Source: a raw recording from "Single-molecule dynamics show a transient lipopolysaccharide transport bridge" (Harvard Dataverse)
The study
The authors film single dye-labelled subunits (LptA, B, C, D or E) of the machine that carries lipopolysaccharide from the inner to the outer membrane of bacteria (inferred to be live Escherichia coli), by TIRF, which lights only the cell side next to the coverslip. The collection compares subunits, arabinose-induced LptC variants and LpxC inhibition with controls.

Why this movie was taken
One of several recordings of labelled LptA (yellow to white; periplasmic subunit, tag and dye unknown) in cells carrying arabinose-inducible extra wild-type LptC. This is the uninduced control, without arabinose; no stimulus is recorded. Blue shows cell bodies from one inverted phase-contrast still taken about 18 s earlier and repeated in every frame, so it cannot show change and may be offset. 150 frames, 0.10 s apart, 0 to 15.2 s, the start of a 51 s recording. Spot-rich 30.7 µm crop, 0.080 µm per pixel, lightly smoothed, static background subtracted, fixed contrast with the brightest objects saturating, no bleach or drift correction. Spots may vanish by bleaching, blinking or leaving the lit zone; some may be dye on the glass. Brightness and spot counts are not comparable between movies.

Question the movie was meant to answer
How do individual labelled LptA spots behave over time, moving or staying in place, when extra LptC is not induced?

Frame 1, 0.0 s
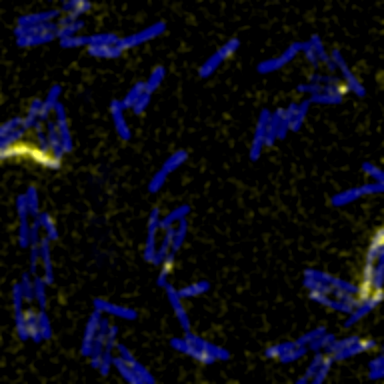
These rod-shaped bacteria, probably *E. coli*, have an inner and an outer membrane separated by the periplasm. In the established model, the ATPase LptB with LptF and LptG extracts newly made lipopolysaccharide from the inner membrane. LptC passes it to LptA, and LptA forms a periplasmic bridge to LptD and LptE, which insert it into the outer surface. LptA is soluble, so a molecule can either diffuse through the periplasm or be held in a bridge docked to LptC and LptD. Extra LptC could shift that balance by adding docking sites; here it is not induced, so this control shows LptA's behaviour without that added expression.

At the start, labelled LptA is sparse. Most cells carry only faint, patchy signal, while a few show compact spots, including at cell ends and where neighbours meet. A spot this sharp within one frame suggests slow or held LptA, since freely diffusing periplasmic protein would probably smear, but dye stuck to the glass could look the same. Two elongated structures are far brighter than single molecules; they may be heavily labelled or damaged cells, and no individual LptA can be resolved in them. Only later frames can separate bound from mobile molecules.

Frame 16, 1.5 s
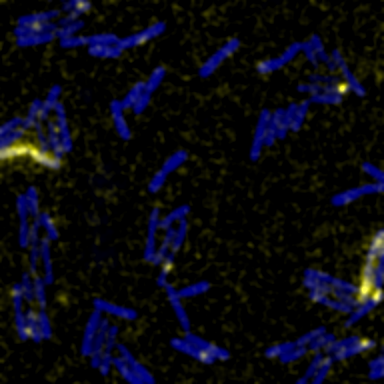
Labelled LptA splits into spots that are held in place and spots that come and go. Four of the compact spots seen at the start, at cell ends, at a junction between cells and on a small clump, stay within about 0.1–0.2 µm for the full 1.5 s. A freely diffusing periplasmic protein would probably cross much of a cell in that time, so this LptA is immobilised. Docking in a bridge between LptC and LptD would explain it, but so would dye stuck to the glass, especially for the steady, very bright spot among the upper cells. A faint fixed spot that flickers outside any cell outline, beside the upper-left cluster, suggests that stuck dye does occur here.

Elsewhere, a spot on one chained cell appears by 0.2 s, fades, then returns at nearly the same place around 1.0–1.2 s. This could be one held, blinking molecule or successive visits to one site. A brief spot at another cell's end near 0.8 s shows no traceable path. The heavily labelled left-hand structure fluctuates by a few per cent with no clear loss, so bleaching is not yet evident there.

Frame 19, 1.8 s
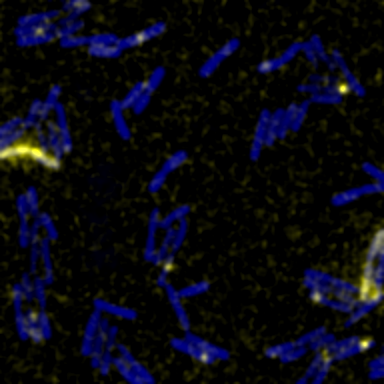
Labelled LptA again shows both long-held and brief behaviour, and the brief spots tend to form at fixed places rather than trace a path. The four steady spots are still within about 0.1–0.2 µm of where they were, so whatever holds them outlasts 1.8 s, whether a docked bridge or dye on the glass.

On a cell beside the heavily labelled right-hand structure, a faint patch near one end sharpens by 1.7 s and stays through 1.8 s. A spot on a chained cell in the upper left dims at 1.6 s and returns at the same place by 1.7 s, which suits a held molecule that blinks, though a second arrival is possible. In the lower-left cluster, a spot appears about 1.1 µm from another at 1.7–1.8 s. The first is still lit at 1.7 s and only flickers, so these are two molecules rather than one that moved.

Local brightness within the right-hand structure also shifts, but its label is too dense to tell movement from bleaching.

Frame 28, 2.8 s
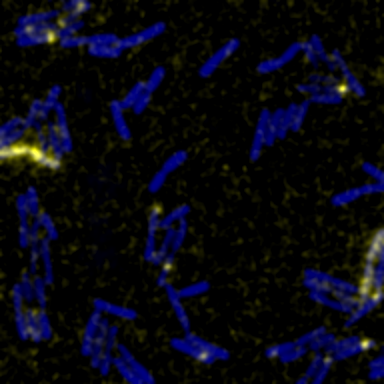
Labelled LptA now shows binding episodes of different lengths. The four steady spots remain in place after 2.8 s, so they are either stably docked or dye on the glass. The spot beside the right-hand structure, sharp since 1.7 s, fades after 2.0 s and is gone by 2.2 s. A spot in the left-hand chain of cells stays put from about 2.1 to 2.2 s and lies about half a micrometre away at 2.3 s before it is lost. Brief docking followed by release would fit both, but so would bleaching, with a second molecule explaining the shift.

LptA signal also recurs at fixed places. At the end of an upper-right cell it fades and returns at 2.2 and 2.7 s, then disappears, as a blinking molecule or repeated arrivals would. A pole in the central group, which had flashed near 0.8 s, is lit weakly at 2.3 s and more clearly at 2.8 s, so LptA visits this pole only briefly so far.

In the upper-left cluster several spots are lit at 2.8 s; one persists from 2.7 s while a brighter one appears about 1.4 µm away, so these are probably separate molecules. The chained cell's returning spot has now stayed dark, suggesting bleaching or departure.

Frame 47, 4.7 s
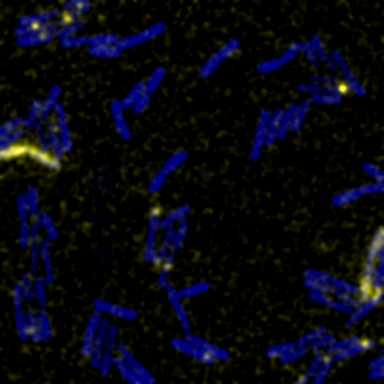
Some labelled LptA now stays at one site for a second or more, while another molecule moves along its cell. In the upper-left cluster, a spot travels about 0.9 µm along one cell between 3.0 and 4.2 s in small steps, is dark by 4.4 s, and signal is back partway along by 4.6 s. The graded path fits one slowly diffusing LptA, perhaps carried on inner-membrane LptC, better than separate molecules. Near it, another spot stays put from 3.1 to 3.7 s, then lies about 0.4 µm away from 4.0 to 4.7 s, through release and recapture or as a second molecule.

The central-group pole is lit at 3.5–3.6 s about 0.3 µm from where the spot settles by 3.7 s, and it then holds to 4.7 s. Arrival and capture predict such a shift; blinking of one fixed dye does not.

The four steady spots persist beyond 4.7 s. The one on the lower-centre clump drops to about half its brightness at 4.4–4.6 s, as loss of one of about two dyes would predict. Those at the lower-right cell end and central junction fluctuate, so fading alone does not show release. The brightest stays fixed and steady, leaving dye on glass plausible there.

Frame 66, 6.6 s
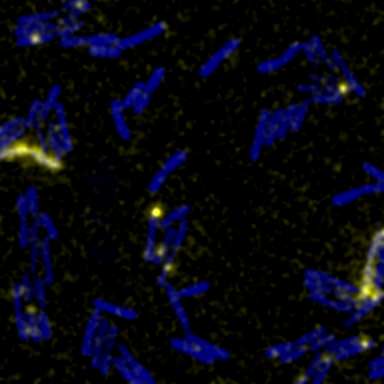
Labelled LptA in the upper-left cluster is held at one site for about a second, then seen elsewhere. A bright spot appears by 5.0 s, about 1 µm from one already lit, and stays within a few tenths of a micrometre until about 6.0 s. At 6.3 s two spots lie about 1 µm apart, and only one remains at 6.6 s. Simultaneous spots require at least two molecules, so linking them into one path would overstate movement. Temporary docking in bridges could explain the pauses, although bleaching and blinking limit any estimate of bound time.

At the central-group pole, the spot dims at 6.3 s, then brightens sharply in place by 6.6 s. A second LptA may have joined, or held dye may have blinked or moved closer to the glass.

One of the four long-lived spots is now lost: the LptA on the lower-centre clump, already halved in brightness, disappears between 5.3 and 5.5 s. Falling in two steps while staying in place looks more like two dyes going dark in turn than one bridge letting go, although successive releases would look alike. The other three keep their positions, and the brightest now varies somewhat, so "steady" no longer describes its intensity.

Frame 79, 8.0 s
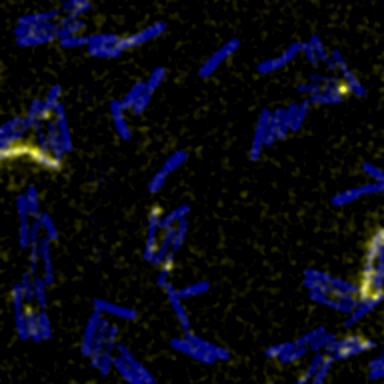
Labelled LptA in the upper-left cluster gives up its held sites: the spot lit at 6.6 s has a neighbour at 6.8 s, both then weaken, and no compact spot remains by 7.5 s. Release into fast diffusion or bleaching would look the same.

In the central group, LptA appears near the lower end of the left-hand cell at 6.7 s while a spot lit about 1 µm away since 6.6 s is still visible, so at least two molecules are present. The newer one stays within about half a micrometre from 6.7 to 8.0 s, wandering more than the fixed spots do. Transient docking or a loosely confined complex would both predict that. The pole above flares only briefly, dimming by 6.8 s, brightening at 7.3 s and dimming again, which argues against a second LptA joining stably at 6.6 s.

At the lower-right cell end, one of the long-lived spots gains neighbours from 7.3 s, and by 8.0 s signal is spread along the cell in several patches. Several LptA molecules, perhaps some mobile, fit better than a single held one. The brightest upper-right spot still does not move.

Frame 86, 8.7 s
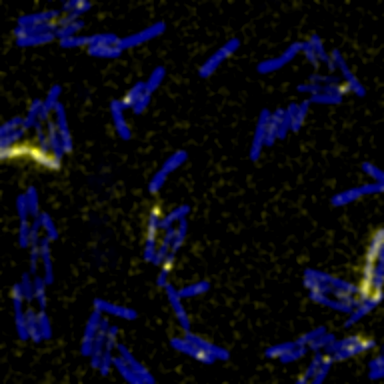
Labelled LptA leaves one site in the central group and reappears elsewhere along the same cell. The lower site, occupied since 6.7 s, is only weakly lit at 8.2 s and is lost by 8.3 s. From 8.5 s, signal stretches over roughly a micrometre nearer the upper pole and stays elongated through 8.7 s. This could be a released molecule moving within an exposure, but two poorly resolved molecules, one newly visible after the first bleached, fit as well. The pole itself stays lit throughout, brightening and dimming in place.

The brightest upper-right spot drops abruptly between 8.5 and 8.6 s without moving, and stays dimmer at 8.7 s. A step this sharp suggests only a few dyes, one or more of which bleached or blinked; it cannot separate docked LptA from dye on the glass.

Elsewhere LptA keeps turning over. The lower-centre clump's site, dark since 5.5 s, relights within about 0.3 µm of its old position at 8.6–8.7 s, through recovery of dye or a new arrival. A new spot sharpens where two cells meet in the upper-centre chain from 8.5 to 8.7 s, as capture of a mobile molecule would predict.

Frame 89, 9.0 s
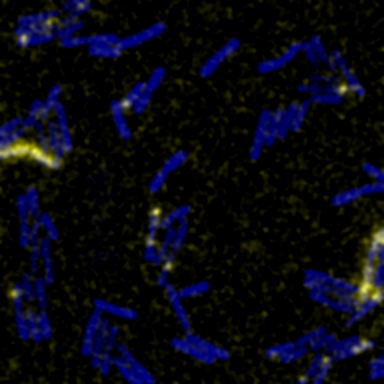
Labelled LptA in the left-hand cell of the central group resolves into two molecules that move apart. The elongated signal splits at 8.8 s into two spots about 0.7 µm apart. By 8.9 s one lies close beneath the upper pole and the other about 1.2 µm farther down, and at 9.0 s the lower one is compact while the pole spot remains. Both are visible in the same frames, so a single LptA shuttling back and forth does not explain this. Two mobile molecules, or one mobile and one newly lit, fit better.

The brightest upper-right spot dims further at 8.8–8.9 s, then recovers in place at 9.0 s. Blinking or changing height therefore explains its recent drop better than permanent bleaching alone. The spot in the upper-centre chain likewise weakens and returns, so its site outlasts the dark spell, by blinking or recapture.

Turnover continues: LptA brightens at a cell end in the upper-left cluster from 8.8 to 9.0 s, as brief docking would predict, while the relit spot on the lower-centre clump lasts only about 0.3 s and is gone by 9.0 s, through release, blinking or bleaching.

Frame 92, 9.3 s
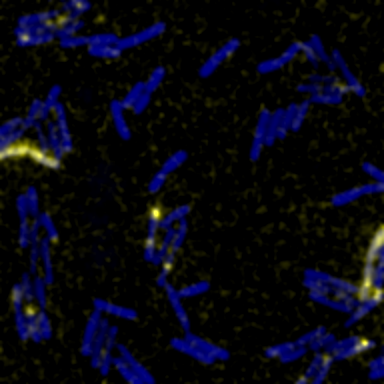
Labelled LptA in the central group's left-hand cell now occupies two sites at once. The lower of the two separated spots stays in place from 9.0 to 9.3 s, within the precision of the fixed spots, so this molecule has stopped moving along the cell. At the upper pole the signal brightens and broadens toward the cell body at 9.1–9.2 s, just after the upper spot was last seen close beneath it, then tightens to a bright spot by 9.3 s. That molecule probably reached the pole and was held beside the LptA already there, though dye recovering from a dark state could add to the rise.

In the lower-left cluster, a spot appears by 9.1 s and holds to 9.3 s, while the one about 2 µm away dims and spreads along its cell. Both are visible at 9.1 s, so they are probably separate molecules.

The brightest upper-right spot falls again and is barely visible by 9.3 s, and the upper-centre chain's spot is lost. Blinking, bleaching or release could explain either. The central junction spot stays put.

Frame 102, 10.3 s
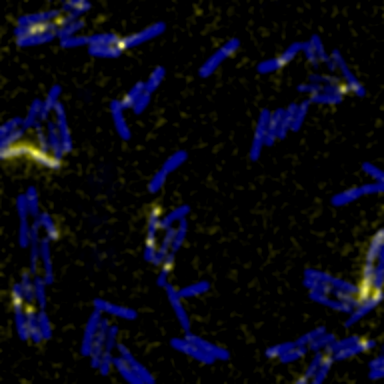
Labelled LptA is now held at several sites at once. In the central group's left-hand cell, the lower spot and the pole spot both persist to 10.3 s, and the lower site has been occupied without moving for about 1.3 s, as docking would predict. The pole dims after 9.5 s and its centre shifts back about 0.15 µm, returning to the place and roughly the brightness it had before the arrival at 9.1 s. The newcomer was therefore probably released or went dark, while the LptA held there longer stayed.

Elsewhere LptA builds up in place: at a cell junction in the upper-left chain, a faint spot at 10.0 s becomes bright and compact by 10.3 s, as capture would predict. On an upper-right cell, signal stretched along the cell at 10.1 s tightens to a spot by 10.3 s, perhaps a mobile molecule being caught.

The brightest upper-right spot recovers at 9.6 s, dims, then recovers again, so permanent bleaching cannot explain its near-loss. The upper-centre junction and a lower-left site also relight in place, by blinking or recapture.

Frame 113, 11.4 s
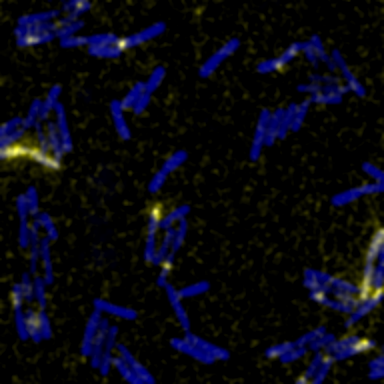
Labelled LptA is leaving some sites while staying held at others. In the central group's left-hand cell, the lower site empties by 10.5 s after about 1.4 s of occupancy. At 10.3–10.4 s another spot lies between it and the pole while the lower one is still lit, so it is a separate molecule. Only faint signal is left there until 10.9 s, and from 11.0 s the pole is brighter and broader toward the cell body. That intermediate LptA may have drifted to the pole and been caught, although recovery of dark dye fits too.

The LptA at the upper-left chain junction has stayed in place for more than 1.1 s, as stable docking would predict. The possible capture on the upper-right cell was brief: that spot is gone by 10.5 s. From 11.0 to 11.4 s, two spots about 1.6 µm apart on that cell are lit together, one of them about 0.3 µm from the lost spot, so two molecules are held there.

In the lower-left cluster, LptA reappears at 10.8 s and spreads into a diffuse patch by 11.4 s, perhaps a molecule becoming mobile. The brightest upper-right spot stays dark from 10.7 s, its longest absence so far.

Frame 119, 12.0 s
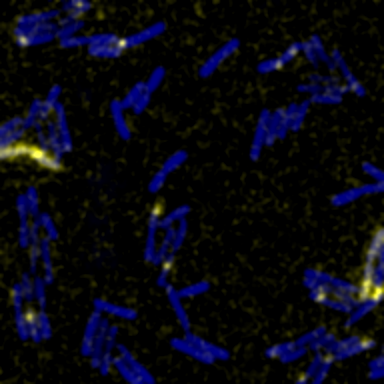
Labelled LptA in the lower-left cluster moves along its cell and back. Compact near the middle of its range until 11.3 s, the spot is diffuse at 11.4 s, lies about 1.2 µm farther down at 11.5 s, then steps back up to about 1.4 µm from there by 11.9 s and stays at 12.0 s. Small successive steps fit one slowly moving or repeatedly captured LptA better than the scattered appearances seen earlier, although overlapping blinking molecules could imitate it. Dye fixed to the glass would not shift this way.

In the upper-left cluster, the LptA spot fades after 11.5 s. A compact spot then appears at the cell end by 11.9 s, about half a micrometre away, and persists at 12.0 s. Recapture or a second molecule would both fit, since no path links them.

The central-group pole dims from 11.7 s without emptying, so any LptA that joined it at 11.0 s was probably lost or went dark. LptA at the upper-left chain junction has now stayed put for about 1.7 s, and the central junction spot also remains.

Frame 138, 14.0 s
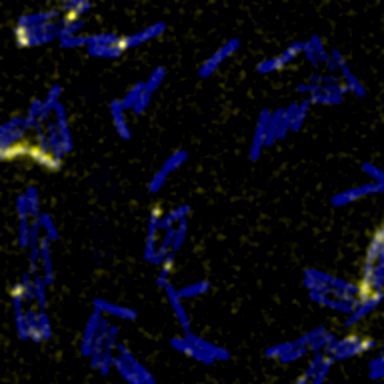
Labelled LptA keeps moving along the lower-left cell while it is held for about a second at other sites. The spot that had moved up the cell blurs at 12.2–12.3 s, then shifts back down in small steps from 12.4 s and is compact at the lower end by 13.6 s, about 1.5 µm away. With the earlier excursion, this is best read as one LptA diffusing slowly along the cell, though the blurred frames leave room for exchange between molecules. The bright spot at 14.0 s lies over 3 µm away, so is probably another molecule.

In the upper-left cluster, the cell-end spot is lost by 12.3 s, but signal returns by 13.1 s and ends at 14.0 s as two adjoining spots nearly 1 µm apart, so at least two molecules are present. On the neighbouring cell, a bright spot lit by 13.1 s persists to 14.0 s while creeping about 0.7 µm. Dye fixed to the glass would not do that, whereas LptA on a slowly moving or repeatedly rebound complex could.

At the lower-right cell end, a second LptA site about 1 µm from the long-lived spot is occupied from 13.1 to 14.0 s. The upper-left chain junction has now held LptA for about 3.7 s.

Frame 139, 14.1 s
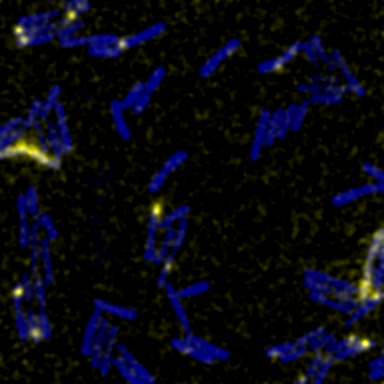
Labelled LptA mostly stays where it was held over this 0.1 s. In the lower-left cluster, a weak, diffuse patch at the cells' lower ends tightens into a compact spot, while the bright spot more than 3 µm away stays lit. Both sites being occupied at once supports the earlier view that these are separate molecules. A compact spot already sat at this lower end around 13.6 s, so a held dye recovering fits the tightening at least as well as fresh capture.

In the upper-left cluster, the two cell-end spots separate more cleanly without clearly moving, which supports at least two held molecules. The central-group pole brightens and stretches outward, its centre shifting by roughly 0.15 µm, so a second dye beside the held one has probably lit up there. The lower-right cell end brightens, while the upper-left chain and central junctions dim, within their earlier flicker. In the heavily labelled left-hand structure, one end dims as the middle brightens, so bleaching alone is not enough, but its label remains too dense to follow.

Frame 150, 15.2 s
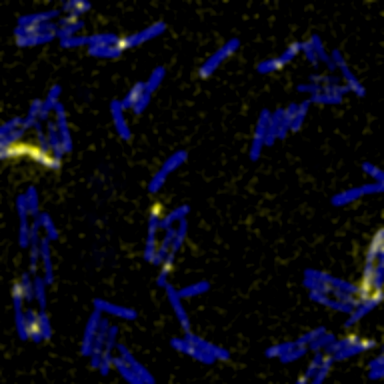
Labelled LptA ends the movie as it began, held at some sites while turning over or moving at others. In the upper-left cluster, both cell-end spots are lost by 14.3 s, soon after they separated. The spot on the neighbouring cell fades, relights at 14.6 s, and then drifts about 0.6 µm from 15.0 to 15.2 s as it weakens. The spot about 1 µm farther along has been fixed since the start and only flickers, so no transfer to it is implied.

In the lower-left cluster, both sites stay occupied for most of the interval, so the lower spot's tightening at 14.1 s was not a one-frame event, and at 15.1–15.2 s that spot starts up its cell again by about half a micrometre. The upper spot blurs and dims by 15.2 s, perhaps released LptA or dye going dark. A diffuse, elongated patch on an upper-centre cell at 15.2 s suggests a mobile molecule.

The central-group pole stays brighter and elongated after 14.1 s, so its second dye was a lasting addition. The upper-left chain junction flickers in place, now held for about 5 s, and the second lower-right site for about 2 s. Without added LptC, these mixed dwell times suit docking and release, but bleaching, blinking and dye on glass prevent measuring bridge lifetimes.

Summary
In the established model, LptC hands lipopolysaccharide to LptA, which bridges the periplasm to LptD and LptE. LptA can diffuse freely or dock in that bridge. Here labelled LptA was sparse and behaved in two ways. Most resolved spots were held. Of four followed from 0.0 s, the central-junction and lower-right cell-end spots lasted to 15.2 s. The lower-centre clump's fell in two steps and was gone by 5.5 s, apart from a brief return at 8.6–8.9 s. The brightest upper-right one dropped at 8.6 s, flickered, and was mostly dark from 10.7 s. Others began partway: the central-group pole was lit from 3.5 s to the end, the upper-left chain junction from about 10.2 s, and two sites on an upper-right cell from 11.0 s. A minority moved in small steps along their cells, notably in the upper-left cluster at 3.0–4.2 s and the lower-left cluster at 11.4–13.6 s. Docking and release fit this turnover, but no bridge was seen directly.

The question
The movie answers this partly. Without induced LptC, most resolved LptA spots stay in place while visible, for a few tenths of a second up to the whole 15 s, and the steadiest show no spread beyond localisation error. Some clearly move. In the left-hand central cell two molecules separate at 8.8–9.0 s; one stops for about 1.4 s and the other apparently joins the pole. The traceable movers spread at roughly 0.1–0.2 µm²/s, a rough estimate from a few short tracks. Fast LptA is probably under-counted because it blurs. Bleaching, blinking and dye on glass, suggested by a faint fixed spot outside any cell, mean that visible time is not bound time. The movie alone cannot show what extra LptC changes; that needs the induced recordings.

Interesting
Held and moving LptA may report which membrane it is tied to. Outer-membrane proteins are confined in islands, and an inner-membrane protein becomes similarly restricted when a colicin links it to the outer membrane (PMC5852019). Inner-membrane proteins in other work diffuse at about 0.05–0.4 µm²/s (PMC4276291), the range of the movers here. Held LptA could then be in complete bridges, and moving LptA on LptC alone. Confidence is low to moderate. Two-colour tracking with LptC and LptD would test it.

LptA signal recurs or builds up at certain cell ends and junctions, notably the central-group pole, where extra signal joined and left at 9.1–9.5 s and was added again from 14.1 s. These may be lasting docking sites, but blinking or glass-bound dye fits too. Confidence is low to moderate. Mapping many spots onto simultaneous cell outlines, and filming unlabelled cells with dye, would help.

Two elongated structures carry far more label than their neighbours, and brightness shifts within them, as between 14.0 and 14.1 s. They may be damaged cells that took up dye, or cells with more LptA. Confidence in the unequal labelling is high, in its cause low. A membrane-permeability dye and a tag-free control would separate these.

